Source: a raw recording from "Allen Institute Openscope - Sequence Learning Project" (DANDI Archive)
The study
Head-fixed mice on a running wheel passively watch three 2 s natural movie clips (A, B, C). Multi-plane two-photon imaging covers four visual cortical areas at two depths each. Random-order sessions come before and after training on fixed A-B-C, to ask whether cortical neurons come to predict a learned sequence.

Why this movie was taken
It is one of many recordings, not chosen for what it shows. Awake male mouse 695164 (144 days, Cux2-CreERT2;Camk2a-tTA;Ai93(TITL-GCaMP6f)) had three earlier training sessions; this is random order, 62 min in. The plane is posteromedial visual cortex (PM), 235 µm deep. GCaMP6f in upper-layer excitatory neurons brightens when a cell fires. Left: fluorescence, fixed contrast. Right: dF/F against each pixel's median in this clip, 0% black to +63% white; decreases are not shown, and steady activity is absorbed into the baseline. Flickering speckle is noise. Four raw frames averaged per frame, about 0.42 s apart, 0 to 59.32 s; 1.21 µm pixels; smoothed; motion-corrected by the authors. Onsets (s): B 0.8, 2.8, 8.8, 12.8, 14.8, 26.8, 40.8, 44.8, 50.8, 54.8, 56.8, 58.8; A 4.8, 10.8, 18.8, 30.8, 32.8; C 20.8, 22.8, 46.8; grey -1.2, 6.8, 16.8, 24.8, 28.8, 34.8, 36.8, 38.8, 42.8, 48.8, 52.8. The mouse runs throughout (3 s means 15-73 cm/s, lowest at 12-15 s).

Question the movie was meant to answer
Which cells, if any, change fluorescence, when, and does this relate to the clips, grey screen or running?

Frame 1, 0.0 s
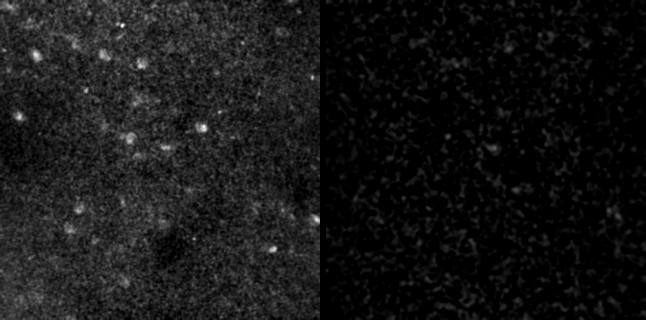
These are excitatory neurons of layer 2/3 in mouse posteromedial visual cortex, a higher visual area that receives input from primary visual cortex and other cortical and thalamic sources. When such a cell spikes, voltage-gated channels admit calcium, which GCaMP6f binds and reports as a rise within tens to hundreds of milliseconds and a decay over several hundred; single spikes may be lost in noise at this frame rate. In other mouse work, such neurons respond sparsely and variably to natural movies, and running can raise or lower their firing. The experiment asks whether cells prefer clip A, B or C, and whether sequence training left predictive activity, although one random-order minute can at most hint at this.

The network is now quiet, late in a grey period, with clip B due at 0.8 s and the mouse running. About a dozen somata stand out in fluorescence, but nearly all sit near their own medians in dF/F, so their brightness probably reflects indicator level, resting calcium or steady firing. Only the elongated soma near the centre of the plane is faintly above baseline, perhaps weak or fading activity, barely clear of the noise. The large dim areas are probably blood vessels or their shadows.

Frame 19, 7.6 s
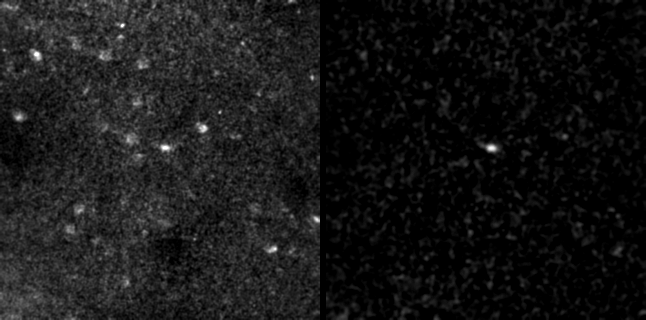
The elongated neuron near the centre of the plane is firing again, about 0.8 s into the grey screen that followed clip A. Its soma stayed at baseline through A, began to rise at 7.2 s and now has by far the strongest dF/F in the plane, about 44%. Neighbouring somata do not brighten with it, so calcium entry in this one cell is likelier than a shift in focus.

This repeats an earlier event. In the first grey the same cell climbed from about 14% to 52% by the time B began at 0.8 s, then fell to baseline by 1.7 s and stayed there through both B clips and A. That would fit firing in grey, or release from suppression during clips, but spontaneous or running-related firing is equally possible after only two events.

A soma toward the upper left rose to about 26% midway through the first B, faded over about a second and rose more weakly late in A. At 4.6 s, late in the second B, a lower-left soma and a small soma to the lower right of the central cell were each raised by about a quarter. The rest of the population shows no shared response to the three clip onsets.

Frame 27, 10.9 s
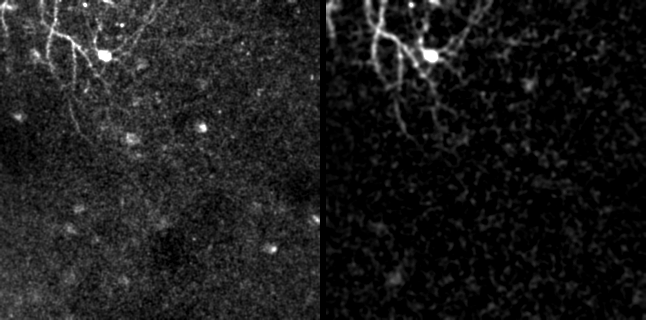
The network is passing activity mainly through single neurons one after another, although a few cells were weakly active together late in clip B. The elongated neuron kept firing through the grey, peaking at 8.4 to 8.8 s, then faded within half a second of clip B's onset and was at baseline by 9.7 s. This strengthens the idea that it is driven by grey or suppressed by clips, though two grey periods are few.

As it faded, its neighbour toward the upper right brightened at 9.3 and 9.7 s, with a thin dendrite, and was back near baseline by 10.5 s. That fits a response to B onset, but the second B drew at most a faint rise and the first none. At 10.1 s, 1.3 s into B, somata at the top-left corner, left of the central cell, below the centre and at the lower left were modestly raised together, which would fit drive from B content.

A soma toward the upper left now lights abruptly with its own dendrites, and a thick branched tree beside it lights too. Back-propagating spikes in a strong burst probably open dendritic calcium channels. The tree's trunks run off the top edge, so it may belong to a second cell. Clip A began only about 0.1 s ago, so A is a doubtful trigger; late B or spontaneous firing is equally possible.

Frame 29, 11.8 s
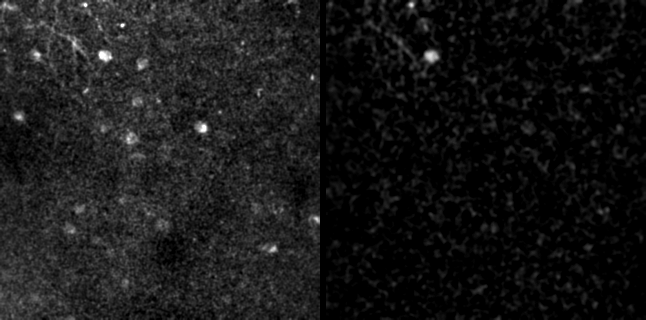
The burst in the upper-left neuron is ending in the first second of clip A. Its soma is still off the top of the dF/F scale at 11.4 s and clearly lower by 11.8 s, as expected when spiking slows or stops, pumps and exchangers clear calcium, and GCaMP6f releases it. A does not hold the cell active, so the burst probably began before A could drive it.

The thick branched tree probably belongs mainly to a second neuron beyond the top edge: its branches converge there rather than on this soma, and they stay bright at 11.4 s after the soma's own fine processes to the upper right have faded. At 11.4 s a faint string of beads also lights, running from near the top edge past the silent elongated neuron and on to the right, with a few short fragments beyond. It fades with the tree, so it is probably an axon, of the off-edge neuron itself or of a cell firing with it. By 11.8 s the tree is almost gone. Thin dendrites, with much membrane for their volume, clear calcium quickly, and the quiet somata show no measurable change that would point to a focus shift. No other cell answers A clearly.

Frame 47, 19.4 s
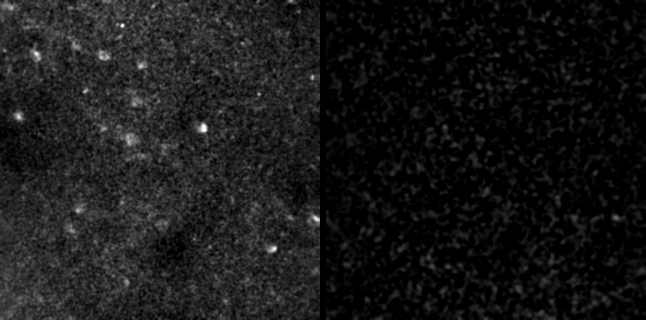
Activity is still passing mainly through single neurons. The upper-left neuron's calcium has cleared by 12.6 s. At 12.2 s, 1.4 s into A, a previously dim soma below the centre fired strongly and was back near baseline by 13.0 s. A small soma near the top, barely visible at rest, then began to rise at 13.0 s and was strongly lit by 13.5 s, 0.7 s into the first B, beside a quiet neighbour. It peaked at 13.9 s and had largely cleared by 15.6 s. It stayed quiet when B began again at 14.8 s, so an onset response is not reliable.

A lower-left soma stayed raised from 14.3 to 17.2 s, with peaks at 14.7 and 16.4 s, near the end of each B. This hints at drive from late B content, but earlier Bs gave no clear match. The slowest running falls at 12 to 15 s, so it may have helped these cells fire; in other mouse work, activity in PM often falls as running speeds up [PMC8967903].

The elongated central neuron rises only weakly, to about 14% at 18.5 s, 1.7 s into grey, which weakens the grey-driven idea. A thin process, probably a dendrite of the right-edge soma, brightens modestly from 17.2 s. By 19.4 s, 0.6 s into A, the plane is quiet.

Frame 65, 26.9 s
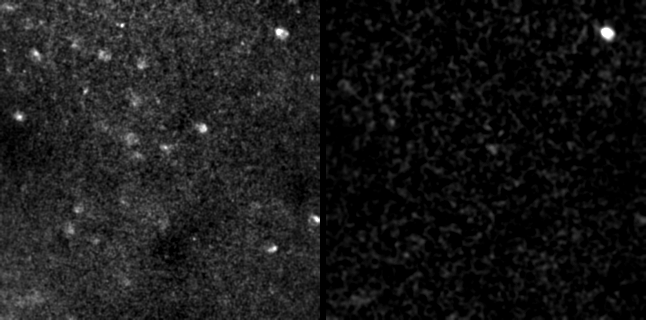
Single neurons still take turns, but the grey screen has now brought two neighbours together. The upper soma beside the middle of the top edge rose at 20.6 s, late in A, went off the top of the dF/F scale at 21.0 to 21.5 s and was fading by 21.9 s, 1.1 s into C. Its calcium rise therefore began before C and bridged the switch, which argues against a C response and for drive late in A. At 23.1 to 23.6 s the small soma just above it fired, early in the second C, as it had early in B at 13.5 s, so it prefers neither clip clearly. A soma at the top-left corner fired in repeated bursts through C, the strongest at 24.8 s as C gave way to grey.

The elongated central neuron fired again from 25.2 to 26.1 s, and its immediate neighbour to the lower left rose with it, mainly at 25.7 s. This repeats the elongated cell's grey events and revives the grey idea, with the weak rise at 18.5 s suggesting an unreliable response. Now it keeps only a weak trace.

A previously dark soma toward the upper right saturates dF/F at 26.5 s, with short lit processes, and is still saturated now, 0.1 s into B. It was at baseline at 26.1 s, so its burst began in late grey, spontaneously or perhaps in anticipation, which one event cannot resolve.

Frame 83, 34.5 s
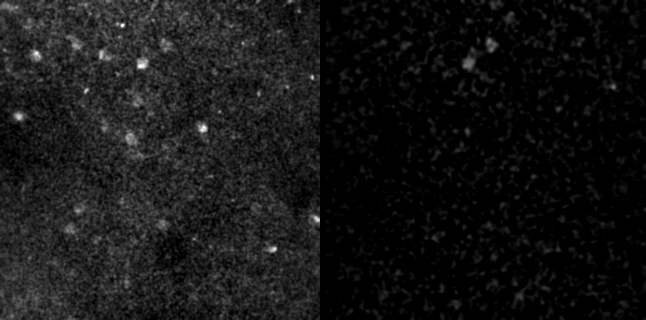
The elongated central neuron has fired strongly in grey again, which adds to the case that it is driven by grey or released from clip suppression. It is near baseline at 29.4 s, 0.6 s into grey, rises steeply at 30.3 s, saturates dF/F with a faint dendrite below it at 30.7 s, still before A could act, and keeps only a trace at 32.0 s. Its onset within grey varies, so a fixed offset response is less likely. The lower-right soma brightens beside it at 30.7 s.

The upper-right burst fades through 27.3 s and has cleared by 28.2 s, so B did not sustain it. The central cell's upper-right neighbour rises at 27.3 to 27.8 s, 0.5 to 1.0 s into B, as it did at 9.3 s, which supports a response to B onset. Its earlier failures make that response unreliable. Late in this B, at 28.2 s, a soma at the far lower left rises, about 40 µm from the one active at 14.3 s, and the small soma below the upper-right neighbour follows at 28.6 to 29.4 s, as it did late in B at 4.6 s.

The cell beside the middle of the top edge, which rose late in A at 20.6 s, rises at 32.8 s as the first A ends and again now, 1.7 s into the second A, together with a small cell nearby. It also fired early in B at 27.3 s, so late-A drive is supported but not exclusive.

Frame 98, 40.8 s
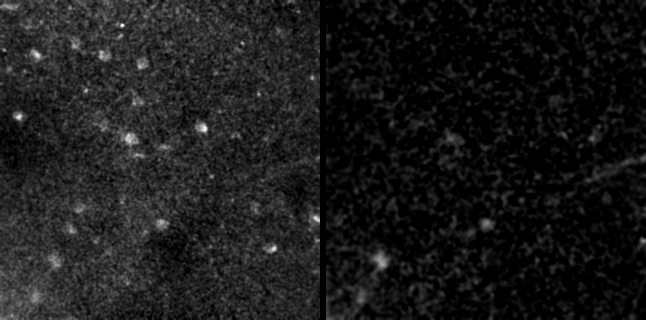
During six seconds of grey, single neurons still fire mostly in turn. The cell beside the middle of the top edge, modestly raised late in A, is already off the dF/F scale at 34.9 s, 0.1 s into grey, while the small cell beside it falls back; it fades after 35.8 s and is near baseline by 36.6 s. Its calcium began rising before clip offset, as at 20.6 s, so drive late in A fits better than a response to the offset.

The elongated central neuron rises only moderately, from 37.4 s to a peak of about 43% at 39.1 s, is weaker by 40.4 s and has faded by 40.8 s, before B could suppress it. This supports a preference for grey, but not sustained firing released by clip removal. A lower-centre soma fires strongly from 39.1 to 40.0 s and is lower now.

Two lower-left somata are now raised at B onset, the upper one already faintly through the preceding grey. It is the cell that rose at 28.2 s, 1.4 s into a B, so this rise before B could act weakens late-B drive for it. A long, diffuse process at the right edge also appears, probably a dendrite lying mostly outside the plane.

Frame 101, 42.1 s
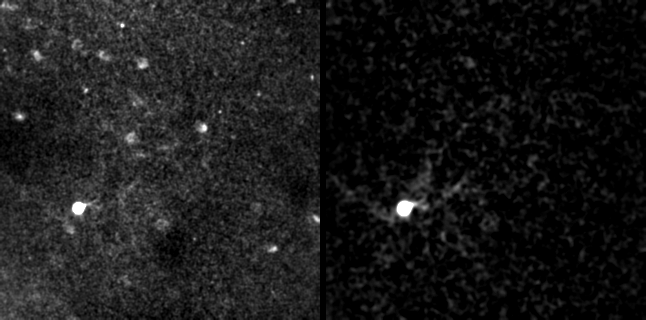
A lower-left neuron has just fired a strong burst midway through clip B. Its soma, at baseline at 41.2 s, is only modestly raised at 41.7 s, 0.9 s after clip onset, and saturates dF/F at 42.1 s, so calcium entered much faster than it could be cleared. Faint processes now radiate from the soma, probably its dendrites, where back-propagating spikes can open calcium channels. That reading is more secure here than for the tree at 10.9 s, because the light is centred on this soma.

This cell is neither the one active at 14.3 s nor the one at 28.2 s; it lies above both. It did rise weakly late in two earlier Bs, at 4.6 s and around 28 s, so mid-to-late-B drive is possible, with very variable strength. The two somata raised at 40.8 s have faded, along with much of the right-edge process.

The lower-centre soma did not simply decay: it stayed raised through 41.7 s, probably with added spikes, and is now near baseline.

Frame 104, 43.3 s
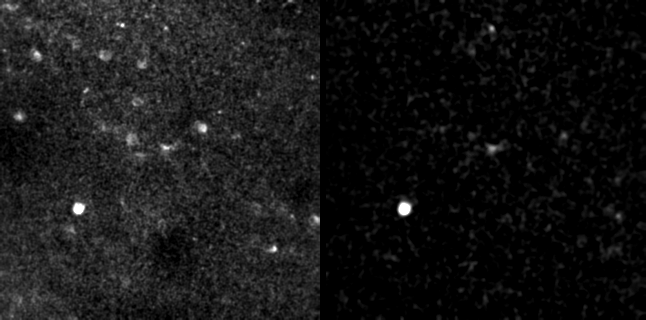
The lower-left neuron is keeping a heavy calcium load in its soma while its dendrites recover. Its processes are still faintly lit at 42.5 s but lost in the noise by 42.9 s, as the screen turns grey, whereas the soma remains off the top of the dF/F scale. Thin dendrites have more membrane per volume, so they should clear calcium faster. Spiking therefore probably slowed or stopped around the end of B, and the saturated soma's shrinking bright area at 43.3 s fits early decay, although saturation could hide continued firing.

The elongated central neuron, at baseline at 42.9 s, is now modestly raised 0.5 s into grey. This adds to its grey preference, but it is a single frame. A small soma to its lower right rose weakly late in B, at 42.5 to 42.9 s, then faded. It rose at the same phase at 4.6 s and just after the B that ended at 28.8 s, so it is a candidate for weak drive by late B content. No group response follows clip offset.

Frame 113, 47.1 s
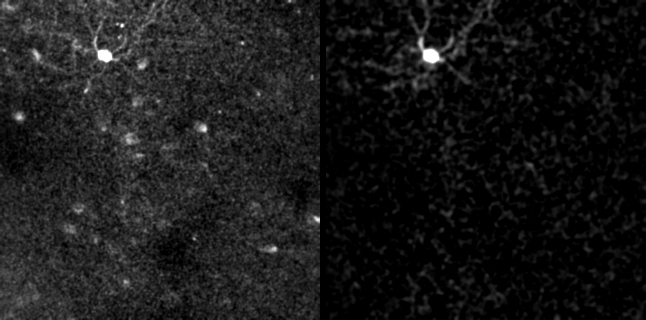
An upper-left neuron has just fired a strong burst around the switch from B to C. Its soma, at baseline at 46.7 s, saturates dF/F now, 0.3 s into C, and most of the lit dendrites converge on it, so back-propagating spikes probably opened calcium channels along them. It is the cell that burst at 10.9 s, then as B gave way to A, so late B content is a possible trigger; but most other B endings drew nothing, and the two earlier C onsets gave no matching burst.

The elongated central neuron strengthened through 43.8 and 44.6 s, then returned to baseline by 45.4 s, 0.6 s into B. This repeats its fade at 8.8 to 9.7 s and adds to the case for grey drive or clip suppression. Its upper-right neighbour rose to about 21% at 45.9 s, 1.1 s into B, another response early in B, although it had stayed silent after the B onset at 40.8 s.

The lower-left neuron was saturated until 43.8 s, partly cleared by 44.6 s and at baseline by 45.4 s. It kept only a faint rise of about 10% from 45.9 to 46.7 s, so any late-B drive is weak and variable.

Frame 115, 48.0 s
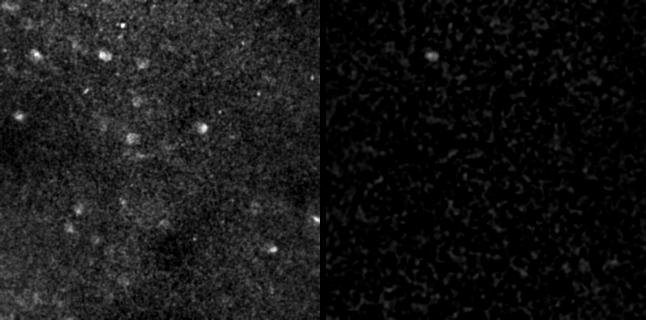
The upper-left neuron's burst is over, and its calcium is clearing while clip C still plays. Its dendrites are almost lost in the noise by 47.5 s, whereas the soma is still bright then and only faintly raised now, 1.2 s into C. That order fits thin processes, with more membrane per volume, extruding calcium faster than the cell body, although a small focus shift may have helped hide the dendrites. Spiking therefore probably slowed or stopped within the first half second of C, so C does not sustain this cell. A brief onset response or a burst begun in late B both remain possible.

This soma cleared much sooner than the lower-left neuron, which saturated for over 1.5 s. That cell may thus have kept firing into grey, contrary to my 43.3 s reading, though a larger calcium load could also explain it.

No other neuron clearly responds to C; the lower-centre soma's weak rise at 47.5 s is barely above noise.

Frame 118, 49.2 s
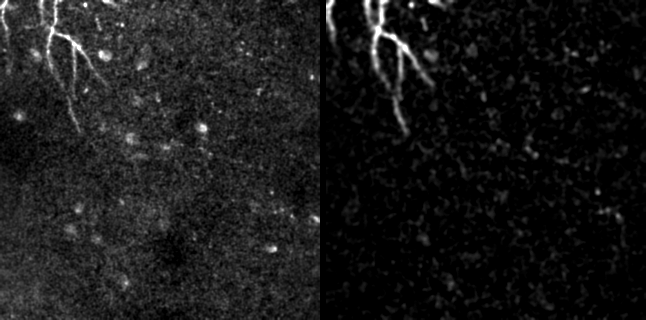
A neuron whose soma lies beyond the top edge has probably just fired a strong burst. Its thick dendritic tree, invisible at 48.8 s, is lit out to its far branches by 49.2 s, 0.4 s into grey. Calcium has probably entered the whole visible arbor through channels opened by back-propagating spikes, perhaps helped by dendritic spikes. The branches converge above the plane's edge, as at 10.9 s, so this is probably the same cell. The nearby upper-left soma, nearly cleared by 48.4 s, is only modestly raised now, which strengthens the case for a second neuron.

Clip offset could have triggered this burst, but the earlier one straddled the B-to-A switch, so no consistent stimulus links them. A string of small beads crossing the middle of the plane, with short fragments on the right, begins to light with the tree. The same beads lit at 11.4 s, so they are probably axonal swellings of this neuron or of a cell that fires with it, rather than a focus effect; the quiet somata are unchanged. The elongated central neuron shows only a slight rise this early in grey.

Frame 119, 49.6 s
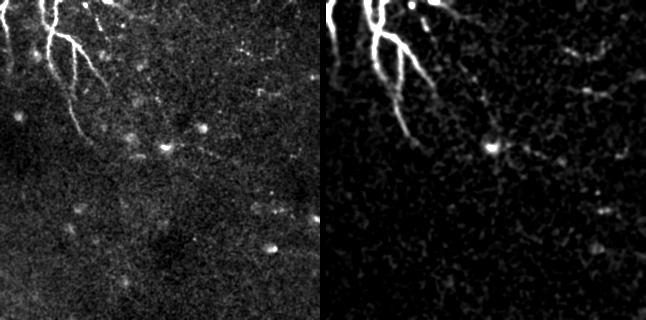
The elongated central neuron has fired a strong burst in grey again. Its soma, near baseline at 49.2 s, saturates dF/F now, 0.8 s after C ended, close to its timing at 7.6 and 25.7 s. Its strong grey events have now followed A, B and C, so grey drive or release from clip suppression fits better than a link to one preceding clip, although the weak rise at 18.5 s shows that the response is unreliable.

Beaded processes appear to run from the soma to the right and toward the top edge, but the same beads lit at 11.4 s while this soma was silent. They therefore probably belong to an axon that passes close to the soma and fires with the off-edge neuron, rather than being this cell's dendrites. That neuron's arbor is even brighter, with more of its branches saturated, so calcium is probably still entering and outpacing clearance. The fragments on the right brighten with it, as the rest of the same axon or of partners would. The upper-left soma dims, its own burst over.

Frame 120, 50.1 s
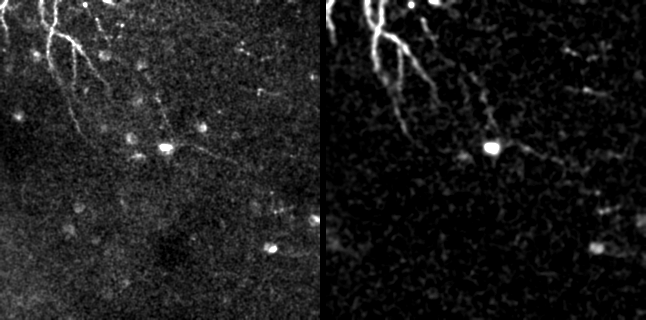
The elongated central neuron is still taking in calcium 1.3 s into grey, so it probably kept firing after its first burst. Its saturated soma now fills nearly three times the area in dF/F. A thin process to the right looks nearly continuous and the beaded string from the top edge now runs down to this soma. Both follow the path lit at 11.4 s, when this cell was silent, so they are mainly the passing axon, although calcium in the cell's own dendrites may fill the gaps next to the soma.

The off-edge neuron has probably stopped or slowed firing. Its far branches dim first while the thick trunks stay saturated, fitting faster clearance from thin dendrites.

The lower-right soma rises moderately, to about 41%, as it did beside the central cell's grey burst at 30.7 s, hinting at a shared grey preference. The central cell's lower-left neighbour also rises, as it did at 25.7 s.

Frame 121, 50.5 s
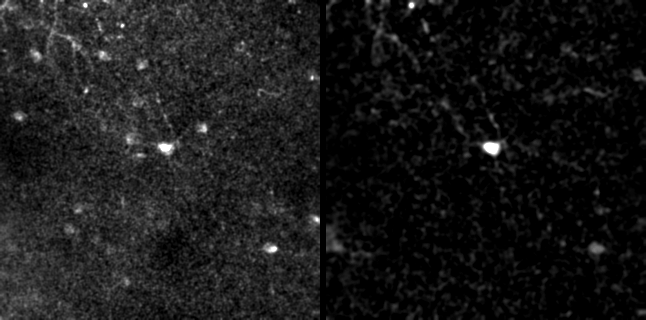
The neuron beyond the top edge has stopped or sharply reduced its firing. Its trunks, saturated at 50.1 s, keep only a faint trace 1.7 s into grey. Far branches dimmed first and the thick trunks followed, as expected if thinner dendrites clear calcium faster. The arbor nearly vanished within about 0.4 s, as at 11.4 to 11.8 s, so brief bursts seem typical of this cell. The quiet somata do not change measurably at the same moment, so clearance rather than a focus shift probably explains most of the loss.

The elongated central neuron remains saturated over a similar area, so it either kept firing or has not yet cleared its calcium load. Part of the beaded string from above still reaches it, while the right-hand beads have faded. A faint second process to the soma's upper left appears only now, after the arbor has gone, so it is more likely one of the cell's own dendrites.

The lower-right soma stays moderately raised, but weaker. B begins in 0.3 s and will test whether clips suppress the central cell.

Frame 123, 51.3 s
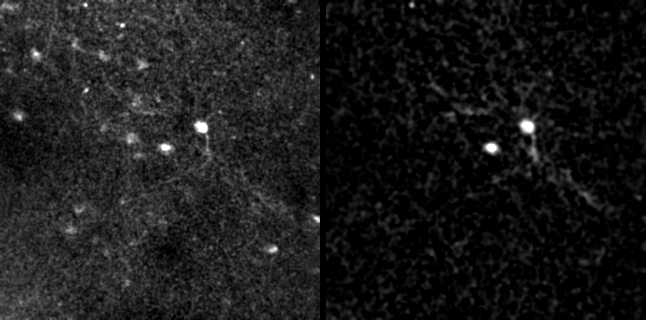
The elongated central neuron's upper-right neighbour has just fired a strong burst, 0.5 s into clip B. Its soma, at baseline in dF/F at 50.9 s, saturates now, and a short process leaves it and leads to fainter branches, one running toward the right edge. Back-propagating spikes have probably opened calcium channels in these dendrites. The same cell rose early in B at 9.3, 27.3 and 45.9 s and never clearly after A, C or grey began. That supports a response to B onset, though an unreliable one, since at least four earlier Bs, including those at 12.8 and 40.8 s, drew nothing clear.

The central neuron is probably starting to clear its calcium. Its saturated area held almost steady through 50.9 s, only 0.1 s into B, and has now halved. Firing therefore probably continued until about the end of grey, and the fall fits suppression by the clip, although a burst ending by itself would look the same. The lower-right soma had also fallen near baseline by 50.9 s.

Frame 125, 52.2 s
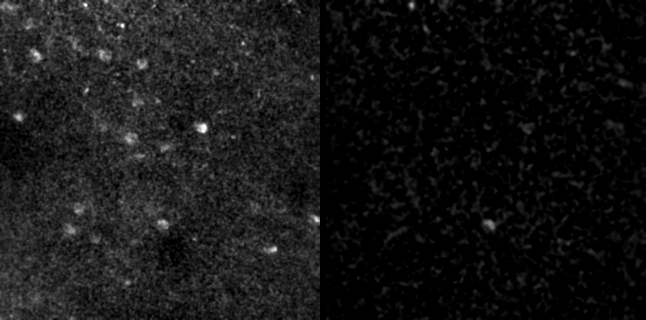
The B-onset neuron and the elongated central cell are both clearing their calcium while clip B still plays. The upper-right neighbour stays saturated at 51.7 s with only a trace of its dendrite left, then is almost at baseline by 52.2 s, 1.4 s into B. It probably stopped or sharply slowed firing in the first second of the clip. Its remaining brightness in fluorescence is its usual resting level. This brief course resembles its 9.3 s event, which modestly favours a transient onset response.

The central cell is only weakly raised at 51.7 s and at baseline now. It has again faded within about a second of B, but several of its bursts ended during grey, so clip suppression remains unproven.

The lower-centre soma rises faintly at 51.7 s and moderately now, probably from a few spikes. Other quiet somata sharpen into rings, so focus may contribute, and its earlier rises in grey and B show no consistent trigger. The lower-left somata show no clear rise, further weakening mid-to-late-B drive.

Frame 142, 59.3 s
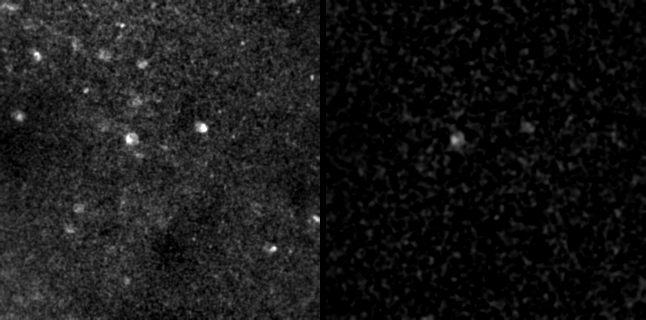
Single neurons keep taking turns, and this minute ends with signs of stimulus preference in a few cells but no shared clip response. A faint lower-left soma, at baseline at 52.6 s, rises at 53.0 s and saturates dF/F at 53.4 s, 0.6 s into grey, with a faint process below it. It stays bright until 54.7 s and is nearly clear by 55.5 s, so clip offset, grey or spontaneous firing could explain the burst. Branches at the right edge light at 53.4 s too, probably from another neuron beyond it. The small soma below the upper-right neighbour rises weakly at 52.6 s, late in B, as it has before.

The elongated central neuron rises faintly, then to about 30% at 54.7 s, during grey, and is near baseline 0.7 s into B, adding to its grey preference. Its upper-right neighbour is raised early in all three final Bs: weakly at 55.5 s and now, and clearly at 57.6 s, although it was already faintly raised at 54.7 s, in grey. B-onset drive is therefore better supported, with variable strength.

The soma to the central cell's left fires strongly at 58.5 s, 1.7 s into a B, and is decaying now. It also rose late in B at 10.1 to 10.5 s, so late-B drive is possible. Running continued throughout, so its influence cannot be separated.

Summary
Layer 2/3 excitatory neurons in PM carry visual signals in sparse spikes, and each burst admits calcium that GCaMP6f reports. Throughout this minute, single neurons fired mostly in turn, and no clip recruited the population. The elongated central neuron was most consistent, rising in eight of nine grey episodes: around 0.8, 7.6-8.8, 25.7, 30.7, 37.4-40.4, 43.3-44.6, 49.6-50.9 and 54-55 s, and only weakly in the ninth, at 18.5 s. Its upper-right neighbour rose early in B, most clearly near 9.5, 27.5, 45.9, 51.3 and 57.6 s. A cell beside the middle of the top edge fired as A ended, at 20.6-21.5, 32.8 and 34.9 s. Others fired rarer, strong bursts: an upper-left neuron at 10.9 and 47.1 s, an upper-right one at 26.5 s, and lower-left ones at 42.1 and 53.4 s. A neuron probably lying beyond the top edge lit its dendritic tree at 10.9-11.4 s and again at 49.2-50.1 s, each time with a string of axon-like beads crossing the plane. Dendrites usually dimmed before somata, as expected if thin processes clear calcium faster. The movie ends with a soma left of the central cell decaying from a burst at 58.5 s, late in B.

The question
Partly. The movie clearly shows which cells changed and when. Two links to the stimulus are well supported within this minute and rarely matched when stimulus labels are shuffled. The central neuron prefers grey: all its clear rises began there, after A, B and C alike, although grey filled only about a third of the movie. Its upper-right neighbour responds early in B: clearly in five of twelve Bs, weakly in three, and never clearly after A, C or grey began. A small soma below that neighbour rises weakly but repeatedly late in B. Firing at the end of A by the top-middle cell (clear in three of five As) is suggestive, because it also fired early in one B. These cells were picked after seeing them fire, and the neighbour's preference is only hinted at in a training recording of the same field. The mouse ran throughout. Several cells fired around the single slow-down at 12-15 s, but one such episode, overlapping B, cannot separate running from clips. One random-order minute cannot test learned prediction.

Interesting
1. The central neuron fired at variable times within grey, and some bursts ended before the next clip. It may be released from clip-driven inhibition, prefer uniform luminance, or fire spontaneously when clips stop. Fairly sure of the grey link, unsure of the cause. Test: align every grey period in the session, vary grey duration and luminance, and regress out running speed and pupil size.

2. The off-edge neuron's whole visible arbor lit and faded within one to one and a half seconds, twice, together with the same beads far across the plane. Back-propagating bursts or dendritic spikes could light the tree, and the beads may be its axon. Fairly sure it is one dendritic tree, less sure the beads are its own. Test: faster volumetric imaging including the soma, then dendritic voltage imaging and tracing of the axon.

3. Two neighbours divide the stimulus: the central neuron fires in grey and falls silent early in B, just when its upper-right neighbour can fire. They may receive opposite clip drive, or inhibition recruited by B may link them. Low confidence in a link, since the neighbour fails in a third of Bs. Test: trial-by-trial correlation over the whole session, then targeted stimulation of one cell while imaging the other.

